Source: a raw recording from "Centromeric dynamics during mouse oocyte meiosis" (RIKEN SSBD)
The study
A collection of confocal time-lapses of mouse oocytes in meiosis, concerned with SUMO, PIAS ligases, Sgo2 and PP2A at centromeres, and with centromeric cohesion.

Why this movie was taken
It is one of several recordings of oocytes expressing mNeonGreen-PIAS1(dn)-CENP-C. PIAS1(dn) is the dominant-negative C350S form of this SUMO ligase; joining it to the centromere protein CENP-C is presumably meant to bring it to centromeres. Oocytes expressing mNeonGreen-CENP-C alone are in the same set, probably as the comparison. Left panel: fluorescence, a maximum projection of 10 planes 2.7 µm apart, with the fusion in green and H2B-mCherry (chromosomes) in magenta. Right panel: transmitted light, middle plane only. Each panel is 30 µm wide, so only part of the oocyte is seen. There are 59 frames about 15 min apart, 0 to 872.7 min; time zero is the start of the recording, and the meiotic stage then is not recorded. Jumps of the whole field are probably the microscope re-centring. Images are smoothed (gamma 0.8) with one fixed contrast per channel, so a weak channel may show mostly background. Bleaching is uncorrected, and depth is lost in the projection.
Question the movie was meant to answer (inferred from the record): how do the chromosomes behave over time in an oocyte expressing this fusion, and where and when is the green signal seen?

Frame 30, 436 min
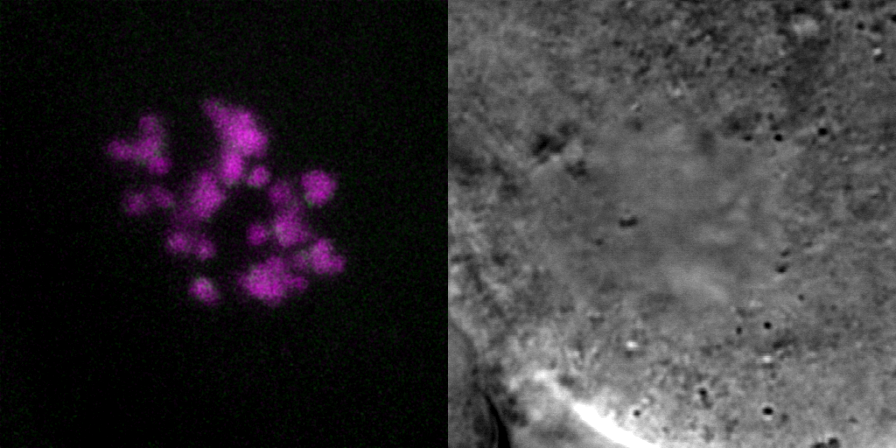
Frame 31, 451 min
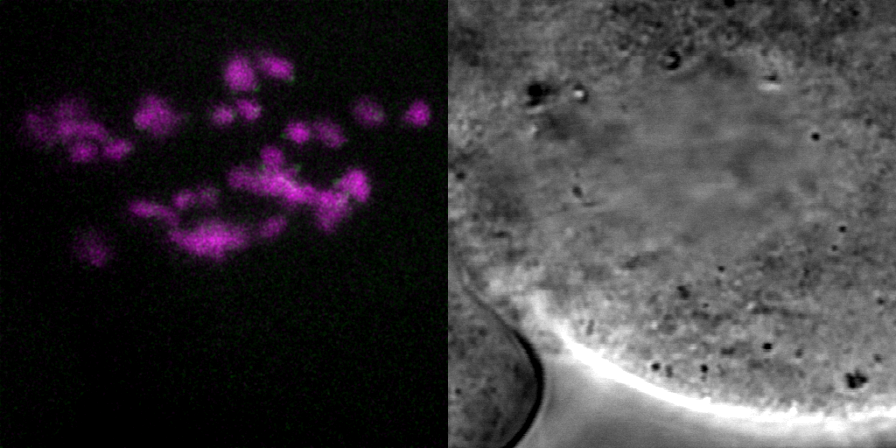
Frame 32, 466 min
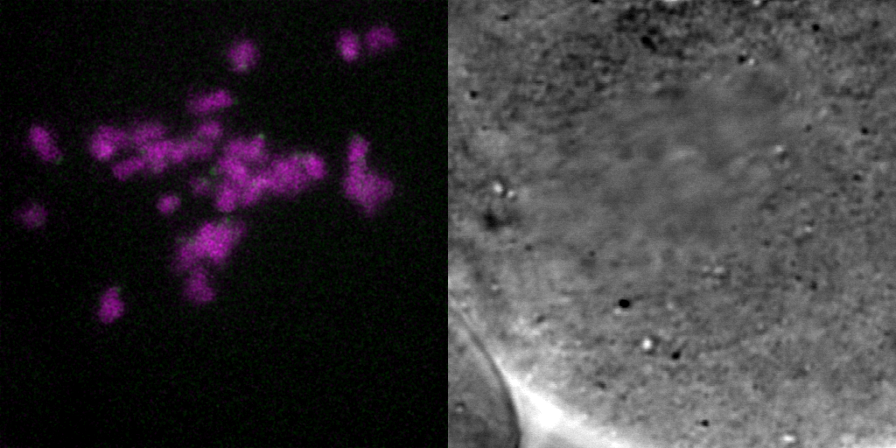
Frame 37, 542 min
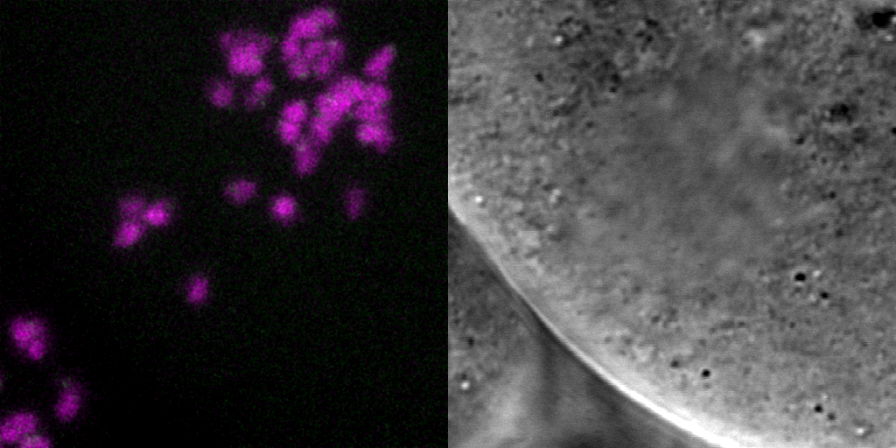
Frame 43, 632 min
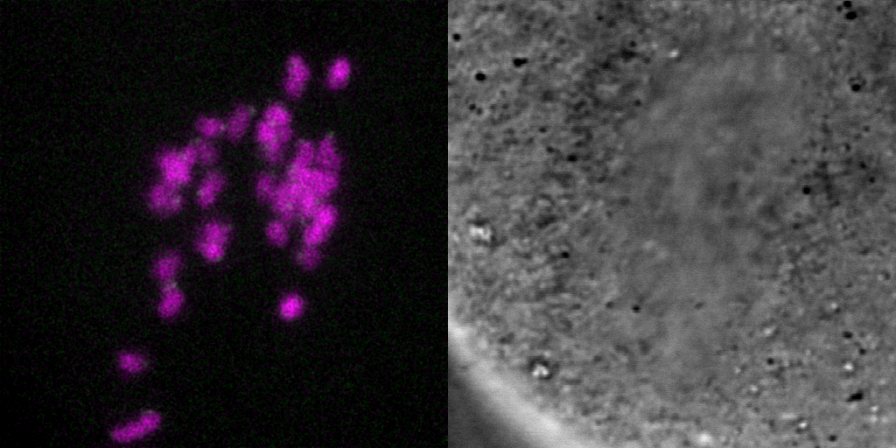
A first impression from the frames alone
Meiosis II chromosomes form a band and lose it repeatedly for over seven hours, without collapse of the spindle zone and without anaphase II. Seen: a crowded set or band forms around 512, 572, 647-692, 737-767 and 873 min and loosens in between, always with stragglers. The clear zone persists and is striated late, so a force-generating spindle probably remains. Meiosis I stragglers in the same oocyte rejoined before anaphase, so the failure is specific to the second division. Inference: intact dyads hold the band while monovalent chromatids disturb it, or kinetochores keep losing attachment. According to the notes, a CENP-C-alone oocyte kept a compact group for about six hours. Recurrent partial success is more informative than simple misalignment, because it implies reversible attachment.

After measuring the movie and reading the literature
Meiosis II chromosomes stay scattered; no repeated cycle
In this mouse egg, chromosomes of the second division stay scattered around a loose band in all 30 frames over seven hours, possibly because many sister chromatids came apart too early, but the suggested repeated forming and losing of the band cannot be told from ordinary frame-to-frame scatter and changes in viewing angle.

The test the finding most needs came out against it: the band does not form and dissolve repeatedly beyond scatter. The best 4.5 µm band holds 0.47-0.63 of the chromatin over 30 frames. It has five peaks where shuffles give 4.8, and no frame-to-frame memory. None of five movies tested shows excess peaks. Planted cycles of amplitude 0.08 would be found in over 90% of trials, of 0.03 in under a quarter, so only large regular cycles are made unlikely. Attachment, 3D rotation and cycles faster than 15 min cannot be tested in these projections.

What is seen is lasting disorder. Chromosome bodies lie apart from the largest cluster in 30 of 30 frames, median seven, and in 25 of 25 frames in L23. In L14 and L15 the group is compact with two or three stragglers. In the one usable CENP-C oocyte, L19, this happens in 5 of 20 frames. A clear zone persists. No anaphase II is seen, as expected in an unfertilised egg.

A single slow change exists, 0.518 to 0.586 to 0.551, in windows chosen afterwards. Projection could have produced it: the chromosome axis turns in that period, and in L19 an apparent face-on to edge-on turn moves the same score from about 0.52 to 0.85. Projection cannot by itself explain bodies apart in every frame.

The cause is inferred. An isolated body carries 3.4% of the signal here and 5.5% in L19 (p=0.001), while meiosis I bivalents give the expected 5% or so in four oocytes. This favours a mixture of dyads and freed chromatids. Three results speak against it: body area equals the control (2.79 vs 2.67 µm², p=0.79), body counts do not differ, and L14 has the same low share yet stays compact. I therefore give it about 70%, for this oocyte, and leave intact but poorly attached dyads as a real rival.

The idea is not new. PMC12436617, citing Ding et al. 2018, states that PIAS and SUMO are required to maintain pericentromeric cohesin after anaphase I, and that unlinked sisters cannot attach bipolarly. PMC8629431 describes unstable univalents moving between poles beside an aligned plate. The source paper itself could not be opened. What remains new is at most one slow partial rise and fall in one oocyte. Tracking in the 3D stack every 1-3 min with a microtubule label, and chromosome spreads, would decide it.

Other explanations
1. True cycles of the whole plate by repeated loss of attachment: about 4%. For: impression by eye. Against: peaks, autocorrelation and spectrum equal shuffles. Microtubule attachment itself: untestable here.
2. Projection and rotation cause part of the apparent gain and loss (added cause, about 60%). For: in CENP-C L19 an intact set goes from about 0.52-0.55 to 0.82-0.85 in the same score as it appears to turn from face-on to edge-on. Against as the whole story: bodies lie apart in 30 of 30 frames. Cannot be closed without the 3D stack.
3. One slow partial congression, then partial spread: about 45% as a description; confounded with rotation, windows post hoc, one oocyte.
4. Intact dyads with defective kinetochore attachment, little cohesion loss: about 18%. For: area and body count equal the control. Against: lower signal share.
5. Phototoxicity or poor health: about 10%. Against: meiosis I completed and clear zone persists; L19 and L14 stay compact. Light and expression not matched.
6. Abnormal meiosis II spindle: about 10%; no microtubule label.

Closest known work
Nearest opened: PMC12436617 (passages read). Same: without pericentromeric cohesin sisters cannot make bipolar, tension-bearing attachments; PIAS/SUMO named as required; single chromatids at metaphase II. Different: separase mutants and spreads; no band over time in the passages read.
PMC8629431 (passages read). Same: chromosomes without stable attachment move pole to pole while host dyads keep a plate in the same oocyte. Different: univalents after REC8/MLH1 manipulation, no PIAS.
PMC8013787 (passages read): arrested meiosis II oocytes hold 20 dyads until activation.
PMC9656630 (opened): background only, no SUMO or PIAS passage surfaced.
Ding et al. 2018: not opened.
PMC11442388, PMC5347135, PMC7617652: search entries only.
Left as new: at most one slow partial gain and loss of the band in one oocyte, confounded with rotation.

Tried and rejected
Cycle tests with planted cycles as positive control and repeated in four other movies: no recurrence. Cluster fraction and axes without polar-body removal: not used for timing; repeated with removal. Watershed body counts and body area: do not separate this oocyte from the control, counted against my explanation. Band perpendicular to chromosome axis: coherence 0.01-0.26, too weak. Number of green dots per body: not counted, late signal too weak. Whole-chromosome tracking: not attempted, since 15 min steps and touching objects leave identities uncertain. L18: first division only around frame 44, not used for meiosis II.

